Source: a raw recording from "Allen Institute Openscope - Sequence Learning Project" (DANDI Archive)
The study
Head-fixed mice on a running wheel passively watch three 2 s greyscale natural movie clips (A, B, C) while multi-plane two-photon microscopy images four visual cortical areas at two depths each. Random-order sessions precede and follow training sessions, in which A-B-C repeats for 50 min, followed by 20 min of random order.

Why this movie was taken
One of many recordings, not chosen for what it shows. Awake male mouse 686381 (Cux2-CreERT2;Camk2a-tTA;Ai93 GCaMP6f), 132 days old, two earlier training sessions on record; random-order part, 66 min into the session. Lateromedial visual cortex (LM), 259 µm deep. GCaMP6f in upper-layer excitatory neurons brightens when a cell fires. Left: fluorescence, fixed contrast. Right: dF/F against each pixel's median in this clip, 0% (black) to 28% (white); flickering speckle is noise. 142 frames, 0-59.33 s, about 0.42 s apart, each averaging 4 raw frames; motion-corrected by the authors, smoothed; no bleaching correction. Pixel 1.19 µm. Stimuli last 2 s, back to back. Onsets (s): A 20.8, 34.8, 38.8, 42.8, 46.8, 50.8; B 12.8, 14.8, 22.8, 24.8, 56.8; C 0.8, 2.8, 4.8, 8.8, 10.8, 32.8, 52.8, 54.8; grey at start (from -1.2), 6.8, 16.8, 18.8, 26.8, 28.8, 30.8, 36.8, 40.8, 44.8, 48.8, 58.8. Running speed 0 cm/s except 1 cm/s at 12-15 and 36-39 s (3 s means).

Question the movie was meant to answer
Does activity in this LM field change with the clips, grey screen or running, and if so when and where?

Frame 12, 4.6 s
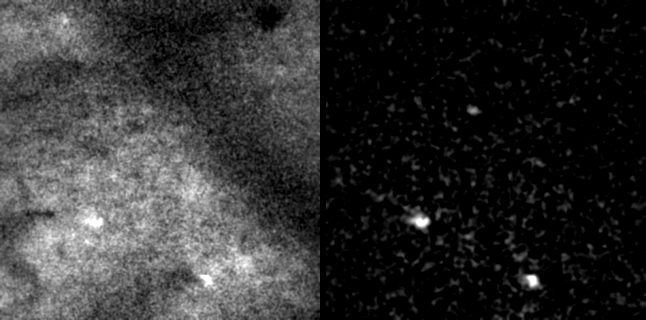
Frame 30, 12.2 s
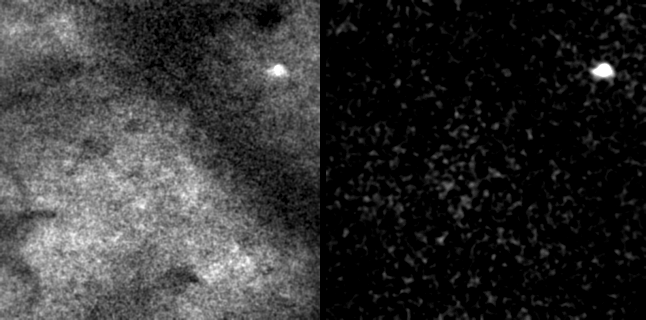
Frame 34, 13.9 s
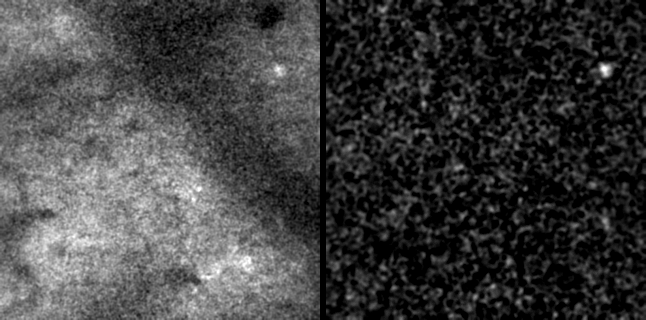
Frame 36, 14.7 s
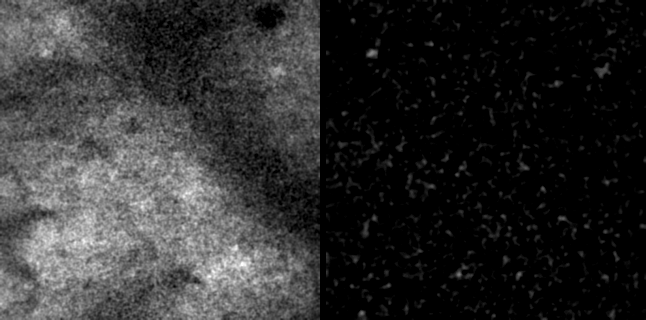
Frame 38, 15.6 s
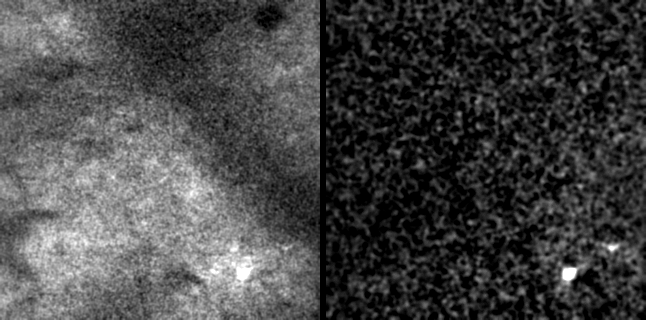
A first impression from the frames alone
One LM neuron marks the end of clip C on all eight presentations. Frames and notes: this unmoved soma brightens about 1.9-2.3 s after every C onset (for example 5.0, 7.2, 13.0, 34.9, 55.1 and 56.8 s), whatever comes next (C, grey, B or A), and after no A, B or grey. Established: V1 neurons fire brief episodes at fixed movie times. Inference: late C content or C's ending drives it. Such reliability is unusual in a field where most cells do not repeat, and C is also the last item of the trained sequence.

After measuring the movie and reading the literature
LM neuron fires near clip C's end
One neuron in a mouse's lateromedial visual cortex lit up about two seconds after the start of all eight showings of film clip C and after none of 22 other stimuli, and what is probably the same neuron did so for four of five showings five days later; this is most likely ordinary tuning to the clip's last moments.

What could not be tested comes first. Clip C was never shortened or frozen, there is no recording of this cell before training, and eye position is missing. What drives the cell is therefore inferred.

The observation itself is solid. One soma in this LM field brightens near the end of clip C on 8 of 8 presentations and after 0 of 22 other stimuli. Peaks reach 14-24% dF/F, 2.0-2.35 s after C begins. The weakest is twice anything obtained by circularly shifting the trace. Of all pixels in the field, only this soma meets a criterion of at least 80% of Cs and at most two other stimuli. Four-frame averaging, smoothing and motion correction could blur the timing by a few tenths of a second but could not create selectivity for C; image shift is at most 0.1 pixel. The surrounding tissue shows a weak C-locked echo, a tenth of the signal, and the response survives neuropil subtraction.

Five days later the same mouse's LM field was imaged 10 um deeper. After registration the soma falls on a soma-shaped site that fired after 4 of 5 Cs, with A, A, B or grey following. It is the only sizeable site in that movie with this tuning, and the fields align better than any displaced map. That it is the same neuron is inferred. Against perfect reliability, it missed one C entirely and fired once during B, in a bin where the mouse was running.

No particular following stimulus is needed, and A and B endings give nothing, so a response to the next clip or to any ending is excluded here. Late content of C and the vanishing of its last image remain. Responses begin at 1.96-2.06 s in this movie and 2.08-2.18 s in the later one, or 0.2 s earlier if frame stamps mark block centres. These intervals do not agree with each other, and the stamp convention is unknown. I favour late content about two to one, no more.

Nothing supports the idea that C matters as the last trained item. V1 of the same mouse holds a site locked to late clip A in 7 of 7 showings, so late responses are not peculiar to C. A learned component stays possible at about 4%.

The nearest paper opened, PMC8397750, describes precise movie-locked episodes kept across weeks in V1; PMC10619982 finds movie-fields in nearly all visual neurons. What is new is one LM example. Such reliability is rare in this field (3 of 96 sites) but not in V1 of the same mouse (16 of 93). No source paper was found. Deciding tests: full-rate traces over entire random blocks before and after training, and C cut short or frozen.

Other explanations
1. Offset of C's final image: about 30%. For: onset within about 0.2 s of the end in both movies; later-movie onset of 2.08-2.18 s fits offset plus visual latency under block start. Against: main-movie onset of 1.96-2.06 s leaves too little latency; block-centre stamps would exclude it in both. A general offset response is excluded here: 0 of 11 A and B endings in the main movie.
2. Learned sequence-end signal or prediction of A: about 4%. For: C ended the trained sequence. Against: present in random order with four kinds of follower; V1 of the same mouse has a site locked to late A in 7/7. The deciding pre-training test could not be run.
3. Onset response to whatever comes next: under 2%; the same A, B and grey onsets not preceded by C give nothing.
4. Eye movement or arousal triggered by C: about 3%; cannot be tested. Running is not required (main movie nearly still) and does not prevent it (the later 14.7 and 34.9 s responses fall in 46 and 29 cm/s bins). The later non-C event may be running-related.
5. Artefact, neuropil or scatter: under 1%. The ring carries a weak C-locked echo, but the soma is about ten times larger and the response survives subtraction.
6. Chance from searching many sites: under 1%.

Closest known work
Nearest: PMC8397750 (opened at passages): V1 layer 2/3 neurons answer a repeated natural movie with sparse, temporally precise episodes whose timing persists across weeks while gain varies. Same: a brief episode at a fixed movie time, probably kept across days. Different: V1, 30 s movie, GCaMP6s, no sequence training.
PMC8397766 (opened at passages): V1 movie responses are reliable within sessions and individual events change amplitude across weeks. Different: V1, no clip-end question.
PMC10619982 (opened at passages): 97% of LGN, V1 and AM-PM neurons have movie-fields, also in immobile mice. Different: spike recordings, AM-PM rather than LM.
PMC10849505 (opened at passages): sequence training in V1 L2/3 gives omission-time activity but little substitution error. Different: V1, no natural movie clips; bears on rival 2.
PMC8967903, PMC9481246 (not opened, search openings only).
Left as new: only the instance, one LM cell tuned to the last moments of a 2 s clip.

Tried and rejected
Survey for clip- and time-locked sites, hit-rate difference at least 0.75: 3/96 main, 3/135 later LM, 16/93 V1 same mouse, 0/155 V1 another mouse, 1/45 AM, 10/139 AM another mouse. Windows were picked after the fact and sites are uncurated maxima, some probably the same cell. So "unusual in this field" stands, but such reliability is not unusual in two of the six movies.
A second late-movie site (280,136) was a C-end candidate: 17.6 and 25.9 MAD at the first two C ends, 2.7-4.0 at the other three, correlated 0.41 with the studied site; silent at the matching place in the main movie. Not counted as a repeat.
Clock calibration from fast cells: earliest fitted onset 0.27 s (block start) or 0.06 s (centre); undecided.
My earlier statement that the ring shows no matching pattern was wrong; a check finds a weak one. A survey script failed once and was rerun.

